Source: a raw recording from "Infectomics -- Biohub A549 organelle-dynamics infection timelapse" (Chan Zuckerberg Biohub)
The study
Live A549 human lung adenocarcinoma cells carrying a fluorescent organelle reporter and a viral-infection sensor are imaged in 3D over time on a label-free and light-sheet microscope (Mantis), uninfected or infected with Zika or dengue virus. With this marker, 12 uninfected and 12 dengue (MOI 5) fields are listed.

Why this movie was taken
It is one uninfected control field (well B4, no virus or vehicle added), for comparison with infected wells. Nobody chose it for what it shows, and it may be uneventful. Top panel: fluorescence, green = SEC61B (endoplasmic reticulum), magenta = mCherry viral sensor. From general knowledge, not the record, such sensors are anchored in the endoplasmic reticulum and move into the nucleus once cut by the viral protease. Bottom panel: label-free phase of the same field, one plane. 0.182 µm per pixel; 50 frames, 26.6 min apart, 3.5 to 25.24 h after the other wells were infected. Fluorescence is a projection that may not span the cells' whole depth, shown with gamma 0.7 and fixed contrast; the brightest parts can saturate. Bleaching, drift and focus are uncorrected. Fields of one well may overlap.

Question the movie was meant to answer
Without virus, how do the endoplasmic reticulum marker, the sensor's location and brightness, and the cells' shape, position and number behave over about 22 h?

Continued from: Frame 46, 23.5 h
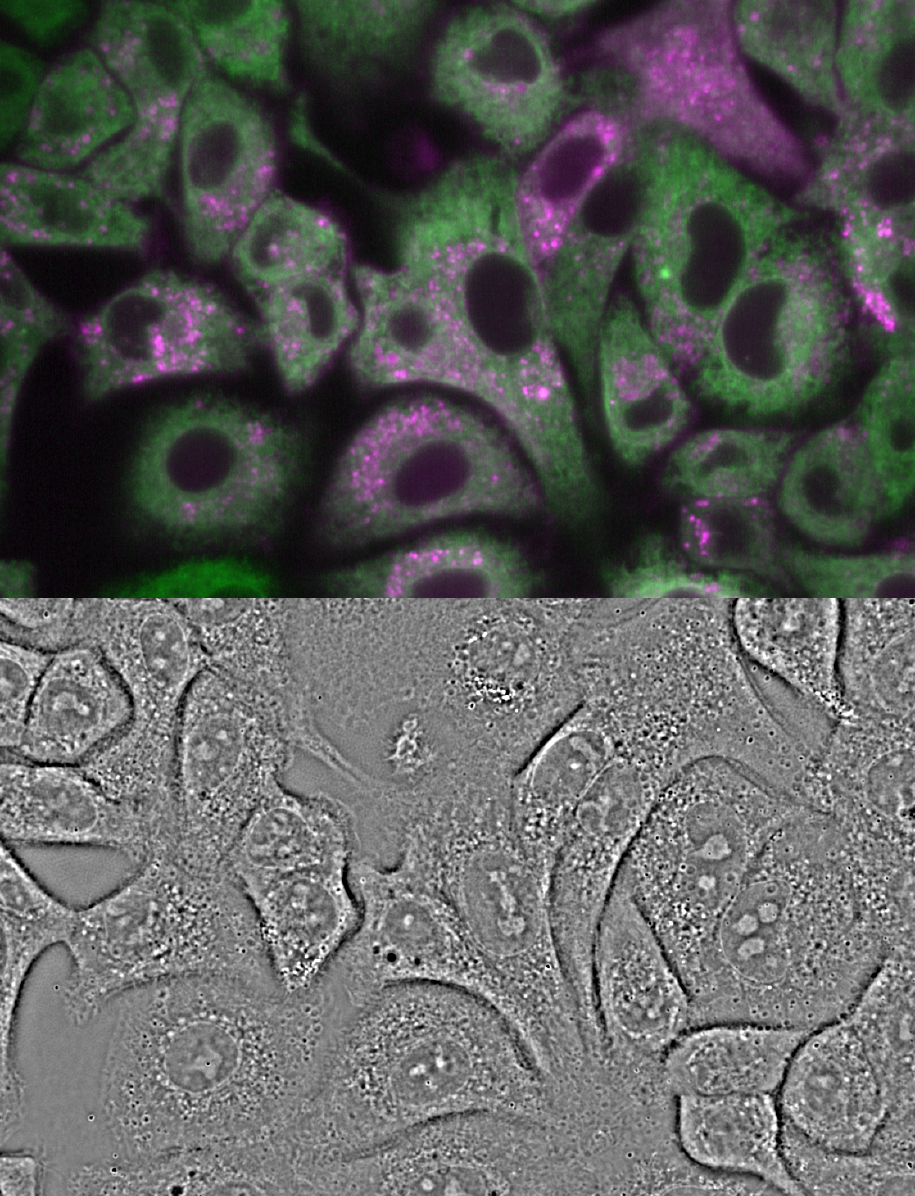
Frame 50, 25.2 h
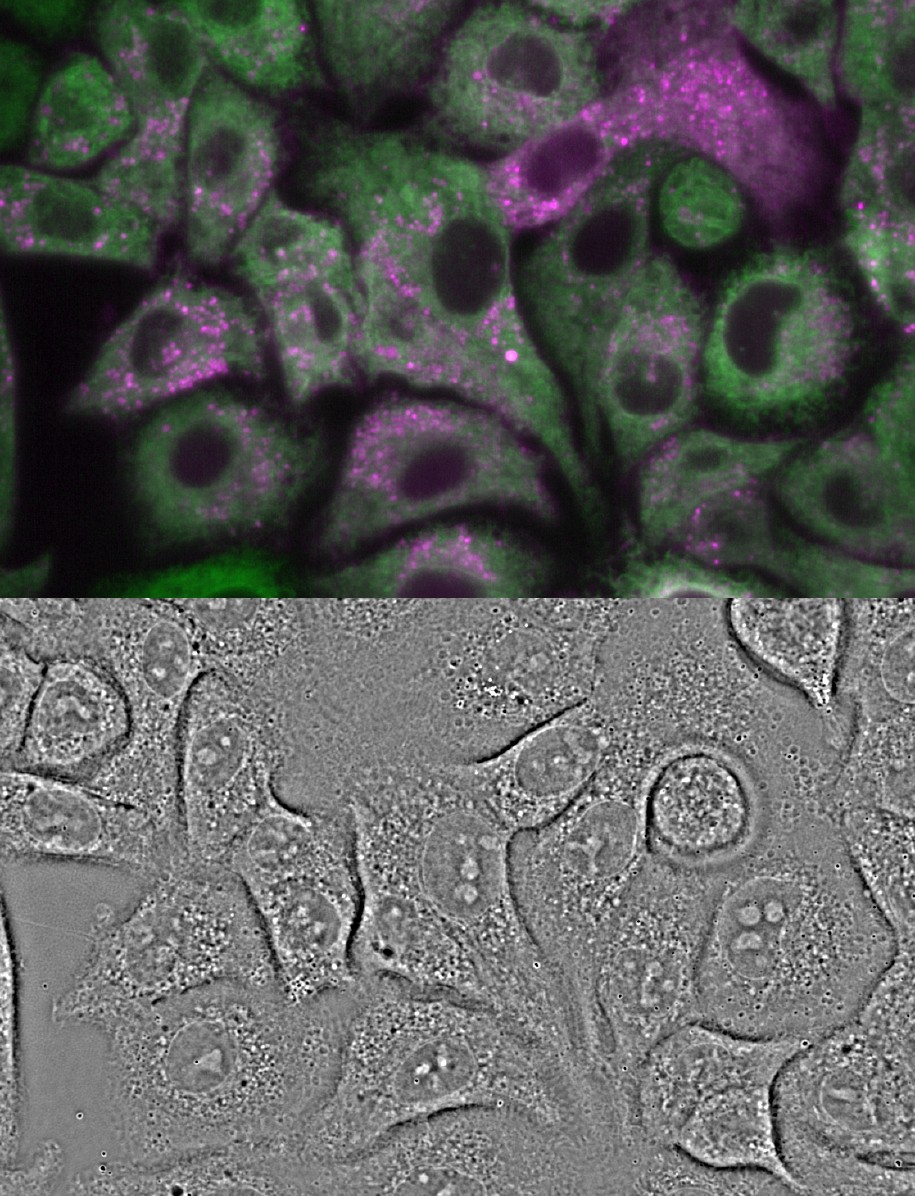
The upper kidney-nucleus A549 cell probably enters mitosis as the uninfected record ends. Still spread, with its nucleus visible, at 24.4 h, it is rounded by 24.8 h and a tighter sphere by 25.2 h. Curved SEC61B-labelled ER sheets fill it with no clear nucleus, but no division is seen. Its neighbour stays spread with its indented nucleus intact, which argues strongly against fusion.

The spindle daughter below widens into the freed space. Its lobed nucleus becomes rounder and larger, probably through import-driven growth; the ER and sensor line across it by 24.8 h fits an envelope fold, not cleavage.

The left-edge cell's two daughters draw apart, leaving only a thin strand at 24.8 h, either a midbody bridge or a retraction fibre. Puncta of the sensor-rich cell redistribute toward its front.

Over 22 h, then, uninfected cells crawl, deform and divide with no clear death. SEC61B signal per cell area has fallen by about 40%, mostly before 16 h, and sensor puncta have dimmed by about a third, while diffuse cytoplasmic sensor has stayed nearly level; bleaching with renewal of the diffuse pool could explain this. No interphase nucleus shows convincing, sustained sensor entry.

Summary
These uninfected A549 cells form a loose epithelial layer that keeps crawling, probably by actin-driven protrusion and actomyosin contraction. SEC61B-labelled ER reshapes with each cell, and sensor puncta disperse or regroup around nuclei, probably along microtubules. A lone cell domes at 6.2–6.6 h and flattens by 7.9 h. The sensor-rich cell advances until about 11 h, then stretches while its nucleus stays nearly stationary, apart from short shifts of about 4–5 µm when its tail retracts (15.5–15.9 h and 22.1–22.6 h). Kidney-shaped nuclei deform and turn together with the dense ER in their indentations.

Division dominates the later hours. Cells round at 15.9, 17.7, 20.8 and 22.6 h and become daughters at 16.4, 18.1–18.6, 21.2 and 23.0 h. A fifth division is probable from 22.1 h, and an upper kidney-nucleus cell rounds at 24.8–25.2 h. ER and puncta pass to daughters, which respread at unequal rates. No cell clearly dies.

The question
Largely answered for this field. SEC61B remains a cytoplasmic network that leaves interphase nuclei mostly clear, but its signal per cell area falls by about 40%, mostly before 16 h. Other uninfected fields, including one whose cells appear to lack the sensor, dim too, so bleaching is likely, though expression and focus may add. The sensor stays outside nuclei and is largely punctate; puncta dim by about a third while diffuse sensor stays nearly level. Nuclear haze comes and goes, with SEC61B at 11.0 h, as focus would cause. In four nuclei followed (two throughout, one at sampled times, one from 7.9 h), nuclear sensor ends similar to or lower than its start, arguing against a late rise. In a dengue field of the same experiment, one followed nucleus is already filled with sensor by 8.4 h, so a comparable shift would have been obvious. Mitotic cells temporarily lose a visible nucleus (15.9, 17.7–18.1 h), so rounding must be separated from cleavage. Shape and position change continually; divisions add cells, but migration across the borders prevents a net count. One field cannot give population rates.

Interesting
First, sensor puncta dim while the diffuse sensor does not, here and in two other fields of the same well. Long-lived mCherry in lysosomes may bleach or be cleared while new synthesis renews the diffuse pool; mCherry keeps its fluorescence in lysosomes in other work (PMC3931630). I am fairly confident of the trend but not its cause, and fields of one well are not independent. Lower light dose, LAMP1 labelling, and blocking synthesis or lysosomal acidification would test it. The late start of division, by contrast, is probably local: another field of this well has a division by 13.3 h, and a cell in another uninfected well rounds at 7.5 h.

Second, the kidney nuclei's indentations turn with dense ER (7.0, 17.3 h). The upper one deepens by 5.7 h and has largely opened by 18.1 h. The nucleus may rotate with the centrosome and Golgi. I am confident of the co-movement, but not of its driver. Centrosome and Golgi labels with dynein or microtubule inhibition would test this.

Third, the sensor crescent overlaps a row of five or six large vesicles at first; by 18.1 h only about two remain visible and the crescent is more diffuse. Their phase contrast is opposite to that of dense nucleoli, so fluid-filled endolysosomes that shrink or empty are plausible, but lipid bodies out of focus could look similar. Confidence is low, because focus could also hide vesicles. LAMP1 and lipid labels, full z-stacks and lysosomal inhibition would test it.

